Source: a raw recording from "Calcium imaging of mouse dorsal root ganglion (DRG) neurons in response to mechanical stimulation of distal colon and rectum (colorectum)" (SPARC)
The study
The authors image GCaMP6f in mouse dorsal root ganglia (DRG) kept ex vivo with the colorectum attached, to study how colorectal sensory neurons respond to mechanical and chemical stimuli and where they lie.

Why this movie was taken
It is one of many recordings, covering several ganglia, mice and stimuli, and was not chosen for what it shows. It films the L6 DRG of a male mouse (23.8 weeks, saline group). The file name indicates mucosal shear (fluid flow along the colorectal lining); "Lyr2" may mean a focal layer, but this is not stated. VGLUT2 sensory neurons express GCaMP6f (brighter when calcium rises); only a small share of a ganglion's neurons serve the colon. Widefield, 175 frames over 0 to 34.8 s, one kept in 12, so brief events can be missed. Stimulus times and scale are not recorded. Top: fluorescence, reduced in size. Bottom: same field, aligned, each spot's rise over its baseline relative to its surroundings (black none, white 4%), lightly smoothed. It hides field-wide changes; focus shifts, movement or debris can also light it up, and rings or crescents are probably dust.

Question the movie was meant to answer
Does calcium change in any L6 DRG neurons during a mucosal shear recording, and if so which, when and for how long?

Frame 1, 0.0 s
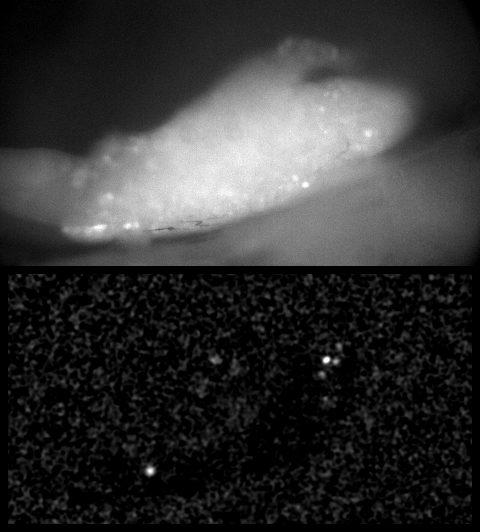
This dorsal root ganglion holds the cell bodies of L6 sensory neurons, each wrapped in satellite glia, with axons running out to the periphery and into the spinal cord. Only a minority innervate the colorectum. Fluid shear along the mucosa can open mechanically gated channels in their endings, directly or through signals from the epithelium. The resulting spikes travel to the ganglion and invade the soma, where voltage-gated calcium channels open and GCaMP6f brightens. Somatic calcium therefore reports afferent firing, though GCaMP6f decays much more slowly than a spike. The recording asks which neurons shear recruits, and for how long.

Most of the ganglion is near baseline, but a few somata already seem to hold raised calcium. A tight group near the notch at one end stands above baseline, one cell strongly and its neighbours weakly, and these match discrete cell bodies in the fluorescence. Another strong spot lies near the ganglion's lower margin, and a fainter one in its upper part. The brightest resting cells, along the lower edge, show no comparable rise, so their brightness probably reflects indicator level or resting calcium. The active cells may be firing spontaneously or recovering from earlier activity; early bleaching or a focus shift could also contribute, and one frame cannot link them to shear.

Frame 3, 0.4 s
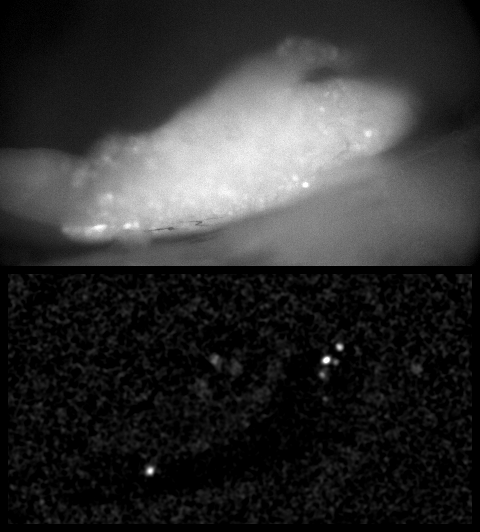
One neuron in the group beside the notch gains calcium over this interval. The cell nearest the notch was only weakly raised at the start, then climbs within 0.2 s and is still higher at 0.4 s. Its rise probably reflects a fresh burst of spikes letting calcium into the soma faster than pumps and buffers clear it. Its strongest neighbour stays high, while the small cell beside that one dims. These differing courses argue against one focus shift or shared bleaching across the group, and suggest that each neuron follows its own afferent input. The ganglion holds still over these frames, so movement at the tissue edge is an unlikely cause.

The strong cell toward the lower margin remains raised, as expected if it is still firing or if calcium and GCaMP6f are recovering slowly. A faint, diffuse patch appears at the ganglion's blunt end, but it has no cell outline and is not convincing activity. Without a stimulus time, the rise cannot be assigned to shear rather than spontaneous firing.

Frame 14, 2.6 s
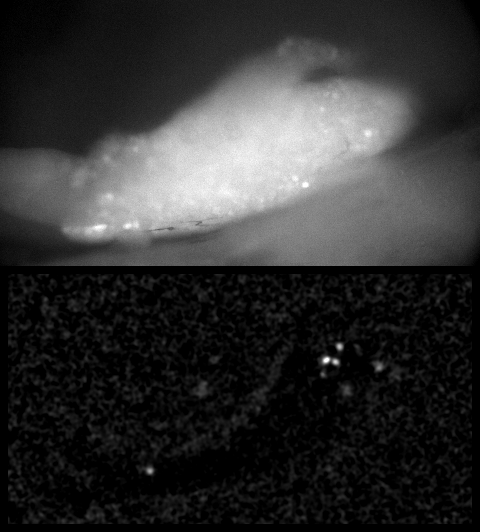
Activity spreads to more neurons near the notch as others recover. The small cell beside the strongest neuron, which had dimmed slightly, gains calcium from 0.4 to 1.2 s and then stays high, probably because renewed spiking keeps calcium entry ahead of clearance. Two more spots toward the blunt end emerge at about 0.8 to 1.2 s, strengthen by 1.6 s and persist. They are broader and fainter than the sharp somata, so they are probably neurons deeper in the ganglion, blurred by overlying tissue, though a slight focus shift could contribute.

Meanwhile, the neuron toward the lower margin fades over about two seconds, as does the lowest clear member of the notch group. That decline fits reduced firing, with pumps and buffers clearing calcium and GCaMP6f releasing it. The strongest cell stays high. These opposite, staggered courses favour separate afferent activity over a shared optical change, but do not show whether shear drives it. The faint diffuse band across the ganglion has no cell outline and is not convincing neuronal activity.

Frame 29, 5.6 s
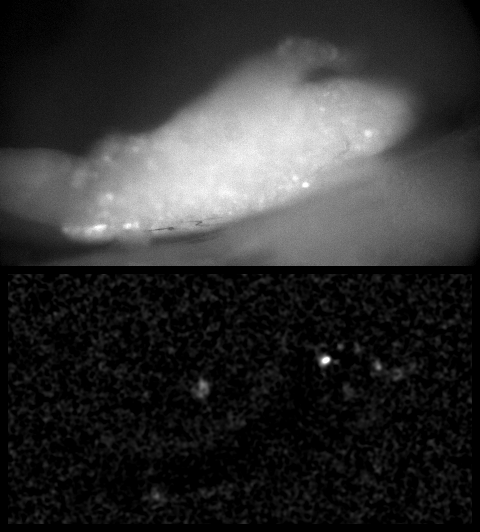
Most of the notch group is now recovering, while its strongest neuron holds calcium up and even gains a little by 5.6 s. The small cell beside it falls from 2.6 s and is nearly at baseline by 4.6 s. The cell nearest the notch fades more slowly, still clearly raised near 5 s and weak by 5.6 s, and the lowest member has gone by 5.2 s. The lower-margin neuron also finishes its decline. These staggered falls fit firing that stops at different times, with pumps clearing calcium; in this kind of preparation GCaMP6f usually returns to baseline within 1 to 2 s (PMC6513768). The strongest cell probably keeps spiking.

A broader source in the upper mid-ganglion strengthens from 2.6 to about 4.4 s and stays up, perhaps a deeper neuron blurred by scatter. Toward the blunt end, one spot vanishes at 3.2 to 3.6 s and returns by 4.6 s. The ganglion keeps still and resting somata hold their contrast, so intermittent firing is likelier than refocusing. A spot at the lower edge builds gradually from about 3 s, but is still too faint to judge.

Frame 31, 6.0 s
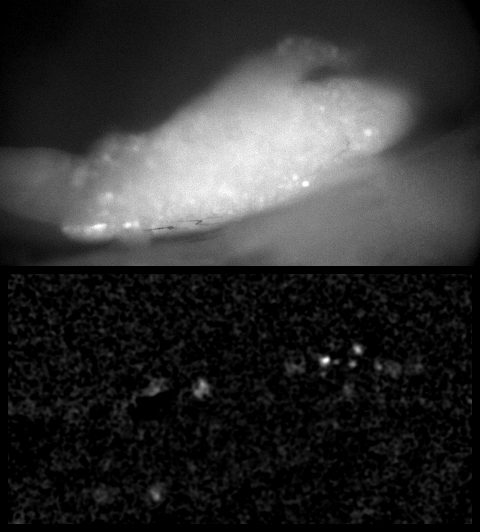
The whole ganglion is tugged at 5.8 s, and two notch neurons gain calcium as it happens. The tissue jumps toward its upper margin by well under a soma's width and is already sliding back at 6.0 s; the bright patch with a dark partner is that moving margin. Fluid entering the colorectum could pull on the ganglion through the attached nerve. Two other shear recordings of this ganglion show a similar shift at about 5 to 5.6 s, so the tug probably marks flow onset, although the stimulus time is not recorded.

The two neurons lie on the blunt-end side of the strongest notch cell, one nearer the notch and one just beneath it, and both brighten from 5.8 to 6.0 s. Resting somata keep their contrast through the jump, so calcium entry is likelier than a focus change. The spikes could come from endings in the colorectum, or from stretch of the nerve itself. The strongest cell and a spot farther toward the blunt end lose some signal, as if their firing is slowing.

The broader mid-ganglion source stays up. The lower-edge spot keeps strengthening, but its rise began before the jump, which therefore did not start it.

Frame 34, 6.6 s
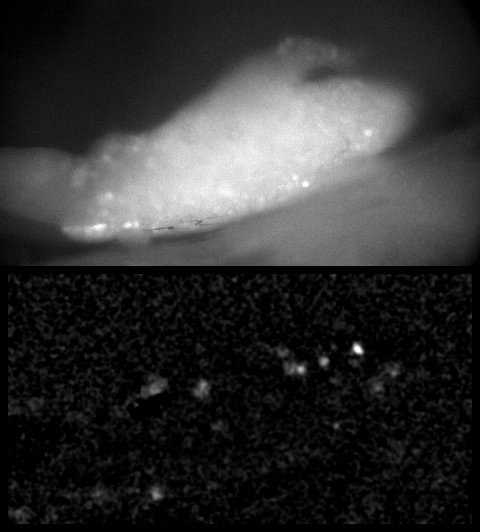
Calcium shifts between neighbouring neurons beside the notch just after the ganglion was tugged. The neuron that had stayed high longest declines steadily from 6.0 to 6.6 s but does not reach baseline, as expected if its firing slows and clearance overtakes entry. Of the two sources that had brightened on its blunt-end side, the one nearer the notch climbs in each frame and is now the strongest, probably under continued spiking, while the one beneath it fades well back. On the opposite side, a compact spot emerges by 6.2 s beside a diffuse patch and holds through 6.6 s, so another neuron was probably recruited. The cell nearest the notch, the small cell beside the former leader and the lowest member lose the last of their signal by 6.4 s.

The ganglion has slid about a third of the way back, yet the resting somata nearby keep their contrast. One set of neurons therefore seems to fall quiet as another starts firing, within a second of the tug. That timing suits a response to flow entering the colorectum or to stretch of the nerve, and these frames cannot tell the two apart. The mid-ganglion and lower-edge sources persist, and a broader spot near the blunt end strengthens.

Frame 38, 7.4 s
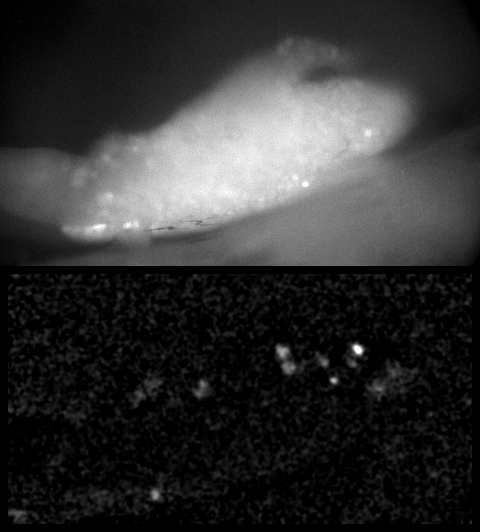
More neurons around the notch gain calcium in the second after the tug. The neuron on the blunt-end side that had climbed stays strongest, probably because spiking keeps calcium entry ahead of clearance, while the one that had led longest falls further toward baseline. Away from the blunt end, a source that was only faint at 6.6 s gains calcium in each frame to 7.2 s and then holds. A separate compact cell below the former leader appears at about 6.6 to 6.8 s and is clearest by 7.4 s, and the neuron just beneath the leader begins to rise again. The compact spot that emerged at about 6.2 s fades into its diffuse neighbour by 7.4 s, a response of about one second.

In another shear recording of this ganglion, cells at the positions of that brief spot and of the cell below the former leader also brighten together just after the tissue shift. This favours real recruitment over chance, although that shift could tug the nerve there too.

The bright margin fades as the ganglion slides back, and resting somata keep their contrast, so the staggered onsets are not a focus effect. The mid-ganglion source weakens, while the lower-edge source is still gaining slightly.

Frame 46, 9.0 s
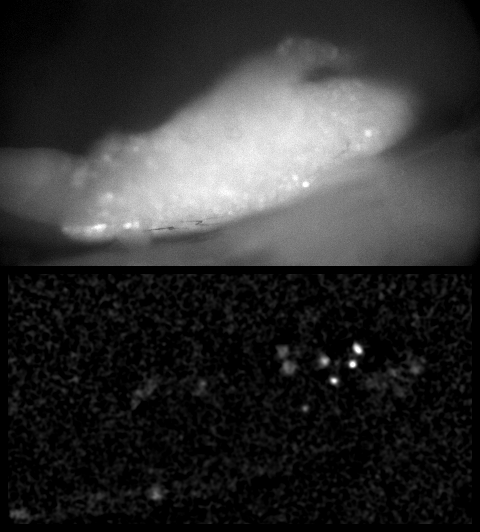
The cluster near the notch keeps several neurons at raised calcium, with two regaining it. The neuron just below the current leader, which had almost faded, brightens steadily and nearly matches it by 8.8 s, consistent with renewed spiking driving calcium entry. The compact source below the former leader strengthens by 8.0 s and holds. The former leader dims until about 8.2 s, then partly recovers by 8.8 s. A small source farther down, diffuse at 8.4 s, becomes compact by 8.8 s and may be another recruited neuron.

The broader pair away from the blunt end weakens, the upper member more, as do the mid-ganglion and lower-edge sources, which fits clearance after firing. A patch at the blunt end peaks around 8.2 to 8.4 s and fades.

The ganglion continues to slide slowly back from the tug, but resting somata among these cells stay equally sharp. The gains and losses therefore probably reflect separate firing. Their link to shear rests only on their following the tug closely.

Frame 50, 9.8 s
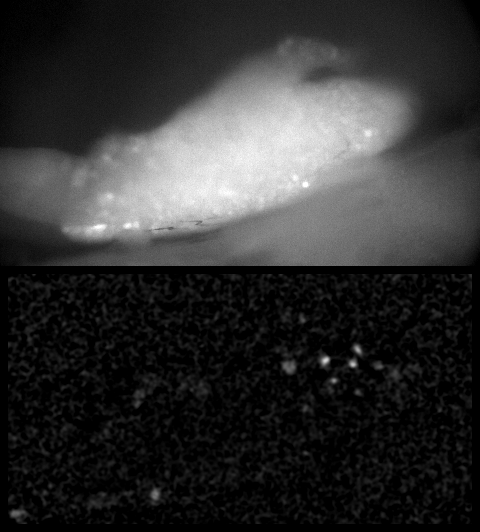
Three of the most active notch neurons now lose calcium signal while the former leader regains it. The small compact cell below the former leader dims first, clearly by 9.4 s. The leader and the neuron just beneath it hold until about 9.4 s, then drop to well below their earlier level by 9.8 s. The former leader brightens from 9.6 s and becomes one of the strongest, as if its spiking has resumed while its neighbours' has slowed and pumps are clearing their calcium.

These falls are within reach of ordinary recovery, because GCaMP6f in these somata usually returns to baseline within 1 to 2 s (PMC6513768), and resting somata show no focus change. The three cells start to fall within about half a second of each other, so they may be losing a shared drive, perhaps as the mechanical stimulus that recruited them wanes or adapts. That is a guess.

Farther from the blunt end, the upper member of the broad pair fades out while the lower persists, so the two are probably separate cells. A faint spot below the group from 9.4 s and another toward the blunt end at 9.8 s are too weak to call recruitment. The lower-edge source remains.

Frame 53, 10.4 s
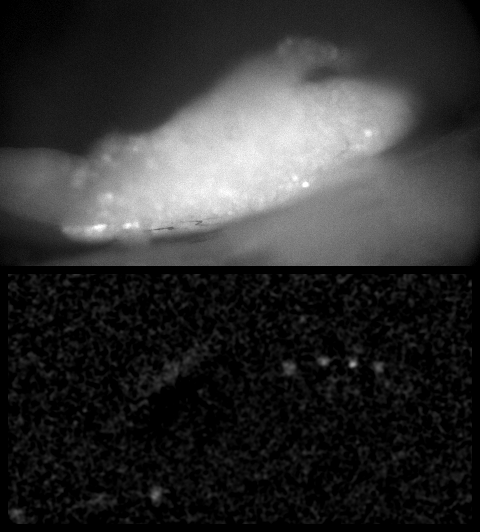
Calcium is clearing from several neurons of the notch group, and the activity is narrowing to fewer cells. The former leader, which had just recovered, dims in steps from 9.8 to 10.4 s. The leader near the notch sinks almost to baseline, and the small compact cell below the former leader is nearly gone by 10.4 s. The neuron just beneath the leader levels off after its earlier drop and is now the strongest, perhaps because continued spiking balances clearance. Their different courses fit separate firing, with each fall taking about the second that calcium clearance and GCaMP6f recovery need.

The spot toward the blunt end that was weak at 9.8 s strengthens by 10.0 s and persists, so a neuron was probably recruited there. The lower member of the broad pair and the lower-edge source change little.

At 10.4 s a bright band with a dark partner shows at the upper margin, away from the active cells. The ganglion does not jump as it did at 5.8 s; it is still sliding back and has recovered most of the way. The band is therefore a local disturbance, perhaps something drifting past the margin, and has no bearing on the neurons.

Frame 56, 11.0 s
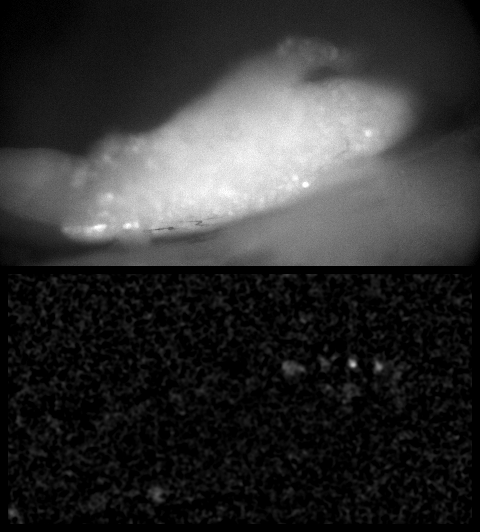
Calcium is now rising in three neurons around the notch group while the former leader continues to clear. The strongest cell, which had only levelled off at 10.4 s, gains signal by 10.6 to 10.8 s and largely holds it. The neuron on its blunt-end side climbs more gradually to 11.0 s, which strengthens the case for recruitment there. The remaining broad source widens toward the group because a compact spot reappears at its edge, in the place where one neuron flashed about four seconds earlier; that cell is probably firing again. The former leader fades stepwise to a faint, broken patch, as expected if its firing has stopped.

The band at the upper margin is strongest at 10.6 s and gone by 11.0 s. It stays local and the ganglion does not jump with it, so it does not explain the gains, and nearby resting somata keep their contrast. By 11.0 s the slow recoil from the earlier tug is almost complete.

The lower-edge source dims, and a diffuse patch below the strongest cell is too weak to call activity.

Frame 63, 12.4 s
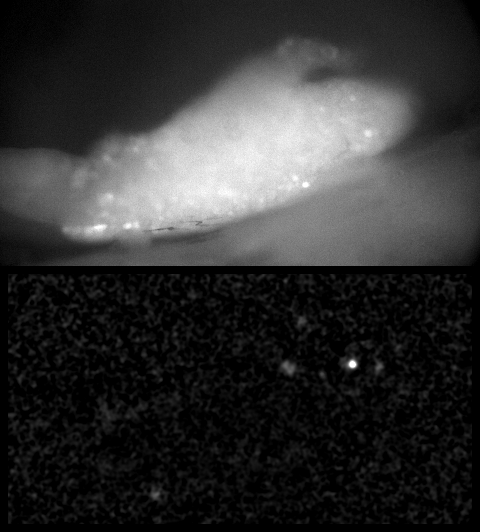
Activity concentrates in one neuron of the notch group, probably because continued spiking drives calcium into its soma faster than it is cleared. This cell, already the strongest, gains by 11.4 s, dips slightly near 11.8 s, then climbs to its highest level of the interval at 12.4 s, when it also stands out as a discrete soma in the fluorescence.

Its blunt-end neighbour strengthens until about 11.6 s, then fades, as expected if its firing slows and calcium is pumped out. The compact spot at the edge of the broad source follows the same course, peaking near 11.6 s and fading by 12.4 s. A small cell appears below the former leader at 11.4 to 11.6 s and weakens. It matches the lowest member of the group seen at the start, not the compact cell that was active between about 7 and 10 s, so a different afferent is involved. The former leader itself is almost gone by 11.4 s, and the diffuse patch below the strongest cell disperses.

The ganglion has settled and resting somata hold their contrast, so these rises and falls probably reflect separate firing. The lower-edge source stays faint.

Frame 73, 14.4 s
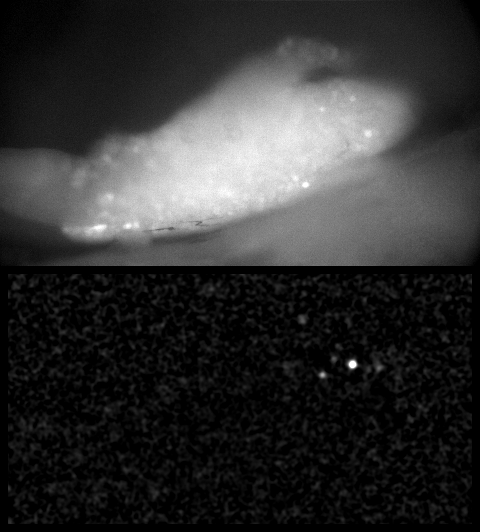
One notch neuron keeps its calcium high throughout, probably through continued spiking, while its neighbours take turns. It stays at the top of the display range, so modest changes in its firing would not show. The small cell beside the former leader, one of the neurons raised at the start, returns by 12.8 s, peaks near 13.4 s and fades by 13.8 s. That fits a short burst or a few spikes followed by clearance. The group's lowest cell holds a weak signal until 13.4 s, then gains calcium stepwise to 14.4 s. The blunt-end neighbour brightens at 13.8 to 14.0 s and partly fades.

The broad source holds until about 13.8 s, then declines over roughly 0.6 to 0.8 s to a trace. GCaMP6f in such somata usually recovers within 1 to 2 s (PMC6513768), and resting somata show no change of focus, so an end to firing can explain the loss. The lower-edge source fades more gradually to a trace by 14.4 s, as expected if its calcium is clearing. Shear remains unproven as the cause.

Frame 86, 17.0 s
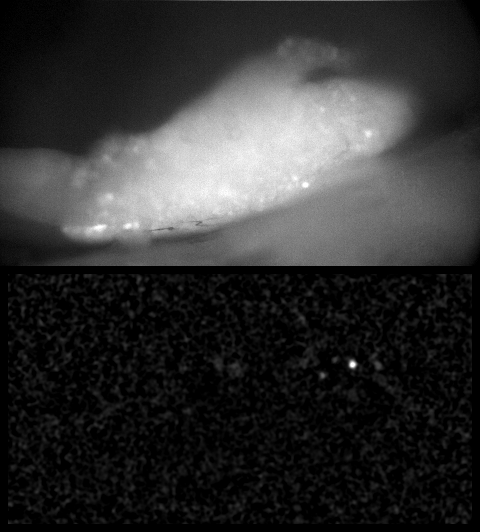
One notch neuron keeps its calcium raised for the whole interval, most simply explained by continuing spikes that balance clearance, while the neurons around it carry much weaker signals. The group's lowest cell, which had just gained calcium, weakens unevenly to a fainter spot by 17.0 s, as expected if its burst is tapering. The cell nearest the notch, silent since about 6 s, is faint at 14.4 s, clearest at 16.2 s and gone by 17.0 s, so it fired for about a second.

The leader dips at 15.6 to 15.8 s and has recovered by 16.0 s, while the blunt-end neighbour fades from about 15.2 s and stays down until 16.4 s. The ganglion does not jump and resting somata keep their contrast, so brief, separate pauses in firing are more likely than refocusing. A source in the lobe beyond the notch comes and goes around 15 s, and another at the lobe's base stays weak; both are too faint to interpret, as is a diffuse mid-ganglion patch at 17.0 s. A response as sustained as the leader's could still be ongoing activity unrelated to shear.

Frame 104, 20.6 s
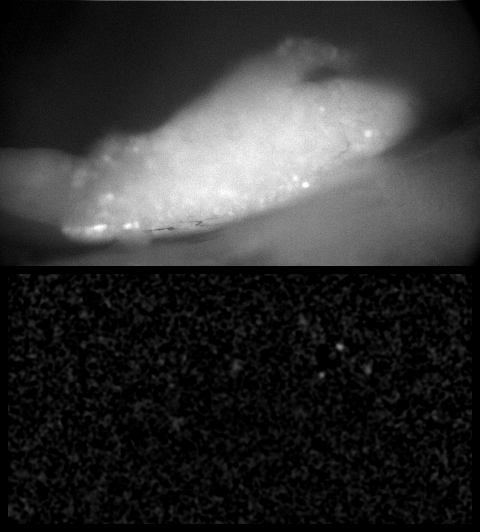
The neuron that dominated the notch group loses its raised calcium, most simply because its firing has slowed or stopped and pumps are clearing the soma. It remains strong to 17.6 s, dips at 18.0 to 18.4 s and recovers at 18.6 to 18.8 s, then drops from 19.0 s and is gone by 20.6 s. A fall over about two seconds fits clearance and GCaMP6f decay, and the brief dip fits a pause in spiking.

As it fades, the cell nearest the notch gains signal from 19.4 to 20.2 s and holds, and a source on the leader's blunt-end side strengthens at 19.4 to 19.6 s and partly weakens. The group's lowest cell vanishes at 18.6 to 19.0 s and returns by 19.8 s, possibly with renewed spiking. These weak gains suggest activity passing to other afferents. The ganglion stays in place and resting somata keep their contrast, so a focus shift is not needed to explain the exchange. The diffuse mid-ganglion patch only flickers.

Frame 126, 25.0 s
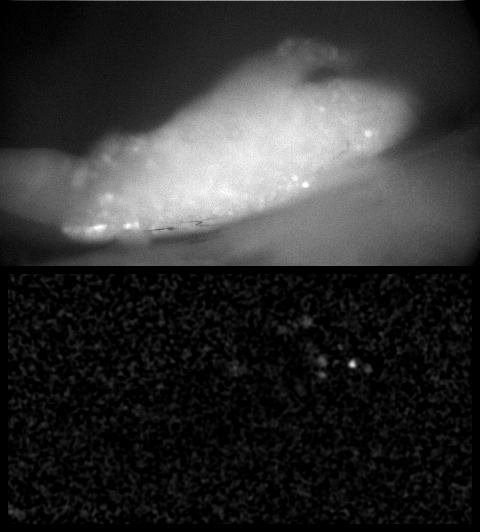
The neuron that had dominated the notch group loads with calcium again, most simply because its afferent has resumed spiking after a pause of about two seconds. It is near baseline until 22.6 s, first peaks near 23.0 s, dips at 23.8 s, then climbs to become the strongest cell by 25.0 s.

Its neighbours flicker on their own schedules. The cell nearest the notch peaks at about 20.2, 22.0 and 23.2 s, each time falling back within about a second, and the group's lowest cell peaks near 21.8 and 23.6 s. A source on the leader's blunt-end side runs nearly opposite to them until 22.8 s. Resting somata hold their contrast and the ganglion stays in place, so these are probably not cells rocking through focus. In this kind of preparation single spikes give GCaMP6f transients, usually above 3%, that recover in 1 to 2 s, and spikes up to about 4 per second can be told apart (PMC6513768). Isolated spikes or short bursts, fewer than one a second, would therefore produce such peaks.

A diffuse signal at the former leader's position appears from 24.6 s and may be that neuron beginning to fire again. The faint source at the lobe's base stays uncertain.

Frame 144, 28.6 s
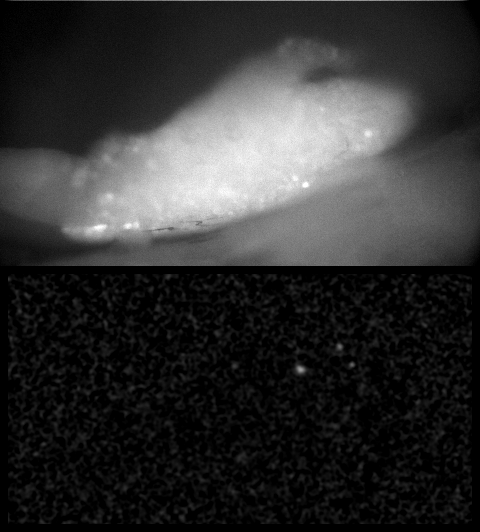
Calcium keeps moving between a few notch neurons, none of which now holds it for long. The neuron that had just regained it falls by 25.6 s, stays weak through 27.0 s, returns at 27.4 s, is low at 27.8 to 28.0 s, shows a brief rise at 28.2 s and then fades. Resting somata keep their contrast throughout, so intermittent spiking explains this better than a change of focus, although falls this quick mean each burst was short.

The former leader, quiet since about 11 s, also returns. It is raised from 25.4 s, with peaks near 25.6 and 26.8 s, and is lost by about 28.0 s. The group's lowest cell dims at 26.8 s while the former leader is bright, so the two fire separately.

The ganglion makes a very small shift at about 27.6 s, roughly a tenth of the tug at 5.8 s. Then two neurons light up: one farther from the blunt end from 28.4 s, in the place of the cell that flashed just after that tug, and the cell nearest the notch from about 28.2 s. One cell answering both shifts would suit an afferent sensitive to change, perhaps to flow starting and stopping, but no stimulus time confirms this.

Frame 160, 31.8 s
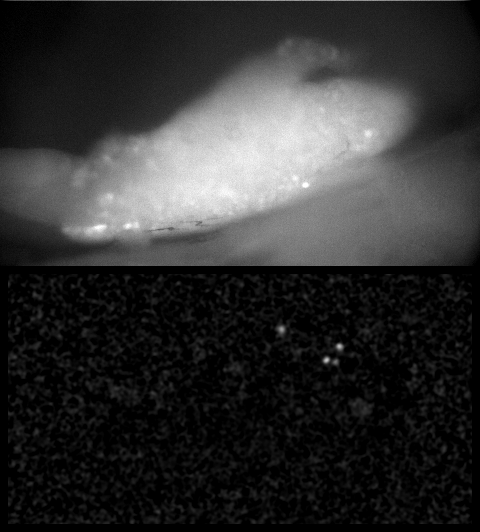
Calcium clears from the recent signals and then rebuilds in the neurons that were active at the start of the recording. From 28.6 to 29.6 s the source farther from the blunt end fades over about a second, and the cell nearest the notch, highest at 28.8 s, drops back by 29.2 to 29.4 s. Falls of this length suit clearance and GCaMP6f decay after a few spikes, and they are not simultaneous.

The cell nearest the notch then returns at 29.6 s, is strong by 30.6 s and is held to 31.8 s. Its return again marks it as a real soma. The two cells just below it follow: the small one rises from about 29.6 s, dips near 31.4 s and regains signal, while the former leader emerges at 30.6 to 30.8 s and climbs until about 31.6 s. These are three of the cells that were raised at 0.0 s, now active with different timing. Near the lobe's base, a source sharpens from a blur at 30.8 s to a compact spot at 31.8 s.

The staggered gains fit renewed spiking in separate afferents. Nearby resting somata keep their contrast, so refocusing does not account for them. The diffuse patch near the bright blunt-end soma lacks a cell outline and is not convincing activity.

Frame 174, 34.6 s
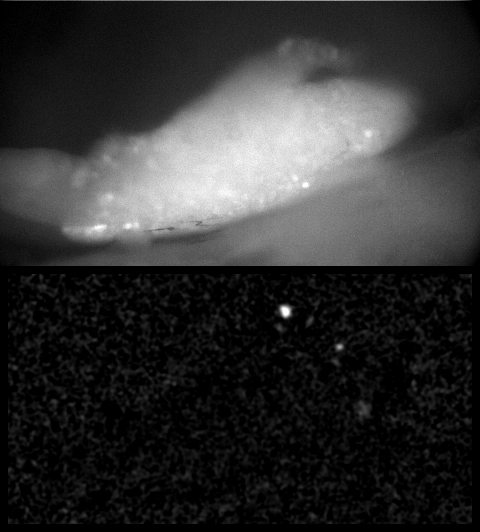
A neuron in the lobe beyond the notch loads with calcium, the clearest single-cell rise of these last seconds. It is not distinct at 32.2 s, is clear by 32.8 s, climbs through 33.6 s and is the strongest signal by 34.2 to 34.6 s. A steady climb over one to two seconds fits a train of spikes whose calcium entry outpaces clearance. The source at the lobe's base fades over the same period, but both are visible at 32.8 and 33.2 s, so this is not one soma shifting position. The lobe shows no jump and resting somata elsewhere stay steady, so focus is an unlikely cause. A cell at this position also brightens strongly late in a recording of this ganglion that was probably made during colorectal distension, so it may well be a colorectal afferent.

The cell nearest the notch vanishes by 32.8 to 33.0 s and returns from 33.4 s. The former leader drops out by 33.2 s and flickers back near 33.8 s, while the small cell beside it declines unevenly. Changes of about a second suit short bursts. The lobe neuron is still high near the recording's end, so its duration and any link to shear stay unknown.

